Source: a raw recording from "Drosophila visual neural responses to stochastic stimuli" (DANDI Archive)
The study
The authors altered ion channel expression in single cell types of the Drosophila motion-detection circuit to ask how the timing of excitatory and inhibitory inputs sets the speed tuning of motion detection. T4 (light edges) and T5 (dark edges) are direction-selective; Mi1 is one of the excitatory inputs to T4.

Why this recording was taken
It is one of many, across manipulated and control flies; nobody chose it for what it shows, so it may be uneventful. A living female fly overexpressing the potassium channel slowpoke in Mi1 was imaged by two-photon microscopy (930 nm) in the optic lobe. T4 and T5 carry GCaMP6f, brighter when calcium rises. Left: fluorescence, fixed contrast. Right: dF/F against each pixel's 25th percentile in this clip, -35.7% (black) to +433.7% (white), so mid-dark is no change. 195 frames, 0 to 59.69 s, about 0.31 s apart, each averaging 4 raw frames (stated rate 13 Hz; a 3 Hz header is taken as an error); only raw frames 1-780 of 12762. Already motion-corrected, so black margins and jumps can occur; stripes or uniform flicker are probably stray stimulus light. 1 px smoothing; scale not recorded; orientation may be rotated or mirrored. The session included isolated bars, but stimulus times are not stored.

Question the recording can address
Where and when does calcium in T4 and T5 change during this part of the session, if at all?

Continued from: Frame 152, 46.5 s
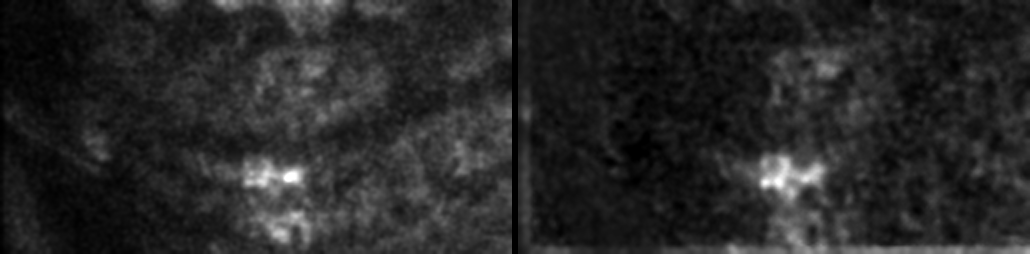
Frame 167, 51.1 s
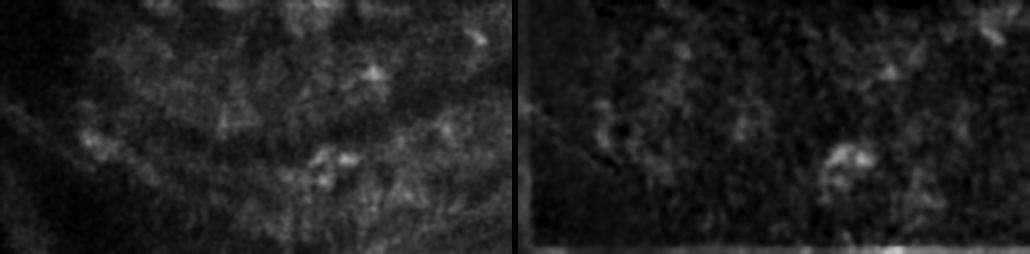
T4/T5 neurons completed a second reverse sweep and then passed to weaker, local activity. The branched cluster of 46.5 s handed over by 46.8 s to a bright strip of seam-facing processes nearer the starting end. By 47.1 s the strongest signal was at the leading tip of that strip, and by 47.4-47.7 s weaker activity had reached the starting end. The order, depth and pace match the reverse sweep at 33.8-35.4 s, so a moving edge is again the likeliest cause. Faint light outside the tissue fell around this time, whereas it rose with the earlier reverse sweep. If it is stray stimulus light, this was probably a dark edge driving T5.

Patches toward the far end were also raised as the front left, and one seam-side spot strengthened again at 47.7-48.6 s, suggesting renewed or prolonged input to one or a few cells. It had largely faded by 49.5 s. From about 48.9 to 50.2 s the far half of the lower band was broadly but weakly active, without an ordered front.

An arched group of spots beside the seam-side site rose at 49.8 s, peaked near 50.2 s and weakened by 51.1 s. These are probably branches or terminals of a few cells, though a slight focus change may sharpen them. Small upper-band spots toward the far end remain modestly raised.

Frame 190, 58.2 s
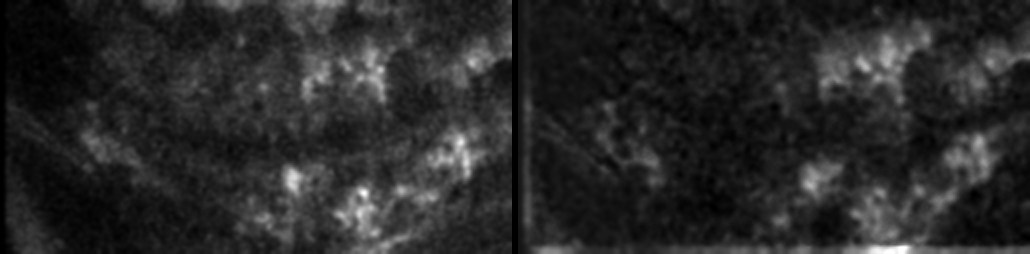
T4/T5 neurons have gone from near rest to one of the most widespread responses so far, with activity in both bands toward the far end. The arched group faded by 52.3 s. As it did, a patch in the middle of the upper band flared at 51.4 s with thin neurites below it, and a deep lower-band cluster was active up to about 52.9 s; by 53.5 s most cells were near baseline, though the starting end stayed weakly raised.

Activity first returned in the lower band. A deep cluster was active at 54.5-54.8 s and weaker neighbours followed at 55.7 s. A compact group nearer the far end then became strong at 56.9 s and peaked near 57.5 s, with upper-band patches across the seam joining from 57.2 s, a compact seam-side spot from 57.5 s and processes at the far end by 58.2 s.

The compact group, the seam-side spot and the upper-band patch lie where the clusters and arc of 8.3-9.2 s lay, and the pattern resembles that earlier one more than most others, about 49 s later. The same columns therefore probably received the same input again. Five of the six flies in this dataset, including this one, show a pattern returning after about 49 s, which points to a repeating visual stimulus rather than spontaneous drive. Recruitment spreads toward the far end over about a second, but with earlier sites still active, so it is not a narrow travelling front. The sharply outlined dark gap in the upper band suggests some focus shift.

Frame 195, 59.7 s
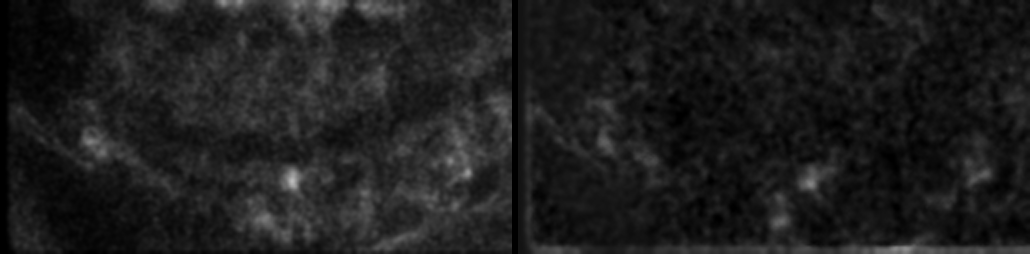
The T4/T5 neurons are returning toward rest as the clip ends. The widespread response faded in place, with no new columns recruited toward the far end, so it does not continue as a sweep. Shared input that weakened across many columns now fits better than a single travelling edge.

The upper-band patches were still strong at 58.5 s, declined over the next second and were at baseline by 59.7 s. Such a gradual fall suggests tapering drive plus GCaMP6f decay. The deep lower-band cluster toward the far end had largely faded by 59.1 s. The branched process beyond it dropped sharply at 59.1 s but partly returned at 59.4 s, probably because of a focus shift on top of a real decline.

A compact mid-lower-band spot stayed active through 59.4 s and remains modestly raised, so one or a few cells probably kept receiving input after their neighbours stopped. The same spot also outlasted its neighbours after the similar response at 8.3-8.6 s, so the persistence looks like a repeatable property of these cells or of their input. A repeat within one fly cannot attribute it to slowpoke in Mi1.

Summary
T4 and T5 neurons compare differently timed inputs from neighbouring points in visual space, so each responds best to one direction of edge motion. Depolarization lets calcium in, and GCaMP6f reports it. Here the processes lay in two curved bands, possibly different layers or compartments, and alternated between near rest (15.4 s, 38.8-41.2 s) and activity.

Four ordered sweeps crossed the lower band. Two ran from the starting end toward the far end (11.4-13.5 s and 23.7-25.5 s) and two ran the opposite way (33.5-35.4 s and 45.8-47.7 s), the reverse pair in both bands. All four crossed the middle third of the lower band at a similar rate, in about 1.1-1.4 s, each site staying above half its peak for roughly 0.6-0.8 s. Successive columns driven by a moving edge probably explain them. Other episodes stayed in place: clusters near the middle at 8.3-9.2 s, the mid-upper band from 25.8 s with a peak near 27.4 s, and many sites in both bands around 58 s. Most cells were returning to rest by 59.7 s.

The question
The movie answers most of it: calcium changed in repeated, ordered sweeps and in several local or sustained episodes. The 24.3 s frame shows a front moving one way, and 34.8 and 46.5 s show the reverse; 0.0 and 59.7 s show low activity. Weaker events are less certain because focus shifted, notably around 27-33 s.

Comparison with five other flies helps with the cause. Strong activity recurs at about the times of the four sweeps in other flies, three of them genetic controls, and the 8-10 s pattern returns about 49 s later in five of the six. The sweeps and that pattern are therefore very probably visually evoked, although the stimulus record itself is missing. The mid-upper activity around 28 s was absent in four of the five other flies, so its cause stays open. The movie cannot prove which signals are T4 or T5, or identify layers. Because controls also show the sweeps, they are not produced by slowpoke; with one fly, 0.3 s frames and unknown stimulus speed, no effect on speed tuning can be read.

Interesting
1. The session probably repeats a stimulus cycle of about 49 s: the cells active at 8.3-9.2 s were active again at 57-58 s, in a similar pattern. Confidence is fairly high because the same delay appears in four other flies. Stimulus times, or the full recording, would confirm it.

2. Opposite sweeps used different depths of the lower band: in its middle stretch both forward sweeps were strongest away from the seam, and both reverse sweeps on the seam-facing side. In other work T4 and T5 axons sort by direction into lobula plate layers, with layers 1 and 2 preferring opposite horizontal directions [PMC5582866]. That would explain it. Confidence is moderate; layer markers and a map of preferred direction would test it.

3. Each direction may have been shown once as a light edge and once as a dark edge. Faint light outside the tissue rose around the first and third sweeps and fell around the second and fourth, here and broadly in the other flies. If it is stray stimulus light, T4 led the first and third sweeps and T5 the second and fourth, each pair sharing a layer. Confidence is low to moderate; known stimulus polarity or separate T4 and T5 labels would settle it.

